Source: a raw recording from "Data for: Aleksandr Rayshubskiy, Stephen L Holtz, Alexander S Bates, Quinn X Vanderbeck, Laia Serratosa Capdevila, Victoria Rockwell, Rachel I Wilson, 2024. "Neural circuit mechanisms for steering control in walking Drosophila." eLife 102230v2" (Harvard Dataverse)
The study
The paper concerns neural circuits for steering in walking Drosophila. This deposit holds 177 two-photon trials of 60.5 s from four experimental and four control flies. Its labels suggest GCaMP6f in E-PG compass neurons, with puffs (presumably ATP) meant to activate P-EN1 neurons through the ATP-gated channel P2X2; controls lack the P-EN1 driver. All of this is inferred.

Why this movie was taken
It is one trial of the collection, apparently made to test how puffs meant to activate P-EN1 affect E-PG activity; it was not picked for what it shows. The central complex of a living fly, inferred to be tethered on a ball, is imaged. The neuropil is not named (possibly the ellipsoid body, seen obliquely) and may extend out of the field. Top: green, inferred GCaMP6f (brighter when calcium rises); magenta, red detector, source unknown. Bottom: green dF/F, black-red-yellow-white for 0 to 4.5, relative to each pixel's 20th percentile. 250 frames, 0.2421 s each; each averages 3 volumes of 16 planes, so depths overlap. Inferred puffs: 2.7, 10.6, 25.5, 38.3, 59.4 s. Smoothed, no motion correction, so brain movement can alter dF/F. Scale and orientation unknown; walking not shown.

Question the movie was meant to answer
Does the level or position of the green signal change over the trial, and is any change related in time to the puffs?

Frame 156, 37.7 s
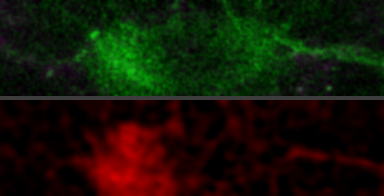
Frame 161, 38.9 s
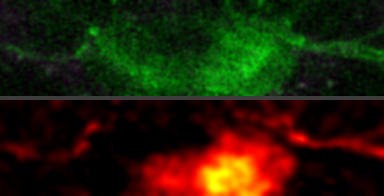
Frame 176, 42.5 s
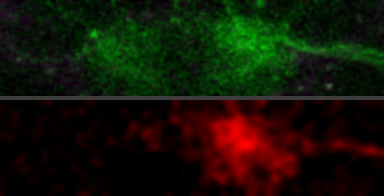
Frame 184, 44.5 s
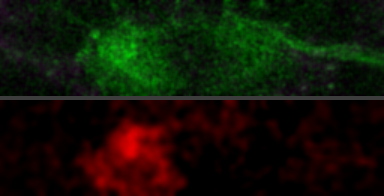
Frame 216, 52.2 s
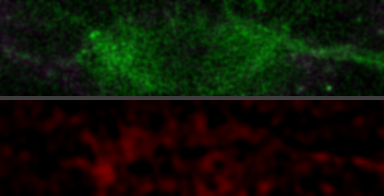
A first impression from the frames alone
After the fourth puff, E-PG activity may make one complete circuit of the ring instead of going out and back. Seen: activity starts in the flank opposite the thicker strand. It appears on both sides of the lower midline at 38.6 s, peaks in the lower flank nearest the thicker strand near 39 s, and lies higher in that flank at 42.5 s. It crosses the upper midline at 43.0 to 44.0 s and is back in the starting flank at 44.5 s. Known: E-PG dendrites tile the ellipsoid body as a ring, and P-EN input shifts the bump. Inference: the puff may have set off one rotation in a single direction lasting about 6 s, so the final 'return' would be a continuation and not a correction back to the earlier heading. The third puff's return looks different, because it swaps with signal along the lower midline. Brain displacement at 38.1 to 38.6 s and the faint early rise at the destination weaken the path.

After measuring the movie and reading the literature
Compass signal jumps, pauses, then circles onward
After one puff the fly's compass signal jumped about a third of the way round its ring, held there for about two and a half seconds, and then went on in the same direction until it was almost back where it started, but nothing shows that the puff caused this last part.

The claim needs three tests. Ball rotation could not be examined, so neither cause nor goal is tested. The direction of the outgoing leg was tested and is inconclusive. A fair puff-free comparison for the onward leg came out partly against a link to the puff.

E-PG neurons tile the ellipsoid body as a ring, and their bump marks the fly's sense of heading. After the fourth puff the bump does follow the path described. In registered, unwrapped frames the phase goes from about 185 to 307 deg within about 0.7 s, holds at 294-317 deg until 41.2 s, then climbs through the right flank and upper midline to about 525 deg at 44.3 s. The total is +315 to +335 deg in 72 variants, falling short of closure; a close return is held only 8.5 s after the puff.

It is a jump, a hold and a sweep rather than one rotation. All five puffs land the bump at 300-324 deg, as the paper's Methods describe. The lower-midline signal in frames 159-160 is not fully explained by fading between two sites, yet the brain was displaced by up to 5.8 pixels then, so that leg's direction is insecure. The onward leg is secure: two-pattern mixtures fail, unlike in puff 3's return, and the tissue was nearly still. Averaging three volumes and 16 planes cannot easily create an ordered sweep over 3 s, but it can hide the path of a fast jump, and the oblique, cropped view distorts arc lengths.

Across experimental puffs that moved the bump and could be followed, 4 of 17 looped: 1 of 4 in fly 17, 3 of 6 in fly 19, 0 of 7 in fly 22. All four loops share one image sense. The control's phase was too weak to show absence. Sweeps as large as the onward leg also occurred without a new puff in fly 19 and the control, so the onward turn may be unrelated to the jump.

The source paper reports jumps and delayed returns, on average by the shortest path. Onward returns are not described in the passages I read, though the Fig. 4D caption allows exceptions. Work on steering toward a goal makes turns either way plausible after large errors. What is left is a small set of individual exceptions in two flies. Ball rotation for these trials would decide: a turn during 41.4-44.3 s in the sense that carries the bump onward would support the explanation, and a still fly would refute it.

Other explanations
1. The puff sets off one rotation (first reader), about 8%. For: both legs have the same sense. Against: 2.5 s hold, fixed landing site, and other large jumps in the same flies that reversed (10.6, 25.5 s here; 3.8, 25.9 s in fly 19).
2. Onward leg is a spontaneous turn or drift unrelated to the puff or a goal, about 40%; it overlaps with the best explanation and cannot be separated from it without walking data. For: the puff-free sweeps; the paper reports that 35% of the few control jump trials returned too. Against: 0 of 21 gated windows more than 8 s after a puff in this movie contain such a sweep, but those windows overlap, and fly 19 and the control have no such windows at all.
3. The outgoing leg has no path, only fading at the old site and appearance at the new, about 60% for that leg. Puff 3's jump fits a mixture (R2 0.97 in frame 107). Puff 4's frames 159-160 fit less well (0.73, 0.61), but those are the displaced frames. The direction of this leg is unproven; without it the event is a jump plus a sweep of about 200 deg, not a circuit.
4. Artefact of motion, depth averaging or display, about 4%. It survives in-plane correction, and a 6.8 px displacement near frame 222 with no logged puff gives no jump to the landing site. Axial motion cannot be tested.

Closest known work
PMC12279373 (source, opened in passages) is nearest: same preparation, jump, delay and return, mean return by the shortest path. Left as new: individual returns that continue in the jump's image direction (4 of 17 jumps, two flies). PMC10881397 (opened, passages): goal-steering model with unstable anti-goal and fast turning there; ATP/P2X2 on PFL2 evokes turns either way in one fly; makes returns in either direction unsurprising, but does not use PEN1. PMC5440168 (opened, passages): P-EN to E-PG shift mechanism and functional connectivity in dissected brains; no post-jump loops in the passages read. PMC10881393 (opened, passages): heading-to-goal steering; no E-PG loops in the passages read. Green et al. 2019, cited by the source for the protocol, was not found and not opened.

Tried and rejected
Geometry and registration sweeps to break the loop: did not. Mixture fits: separate the 4 onward legs and puff 3's return, but inconclusive for puff 4's outgoing frames and for late returns of puffs 1 and 2. Ungated null: 20% of puff-free 6.3 s windows in this movie, and 10% and 19% in the two fly 22 movies, covered 300 deg or more; treated as weak-phase wraps. Gated at R: 0 of 65, 58, 59 and 28 overlapping windows, none usable in the control. That null was partly unfair, because the loop is a 120 deg imposed jump plus a 200 deg sweep; testing the sweep alone found puff-free examples. Control apparent loops after puffs at 4.2 and 23.7 s (-354, +346 deg): rejected because R falls to 0.03 and 0.02, but this means the control cannot show absence. fly19_trial11: no tissue. A check stopped on an error after its mixture fits; the rest was rerun in checks. Gates were chosen after seeing the data.

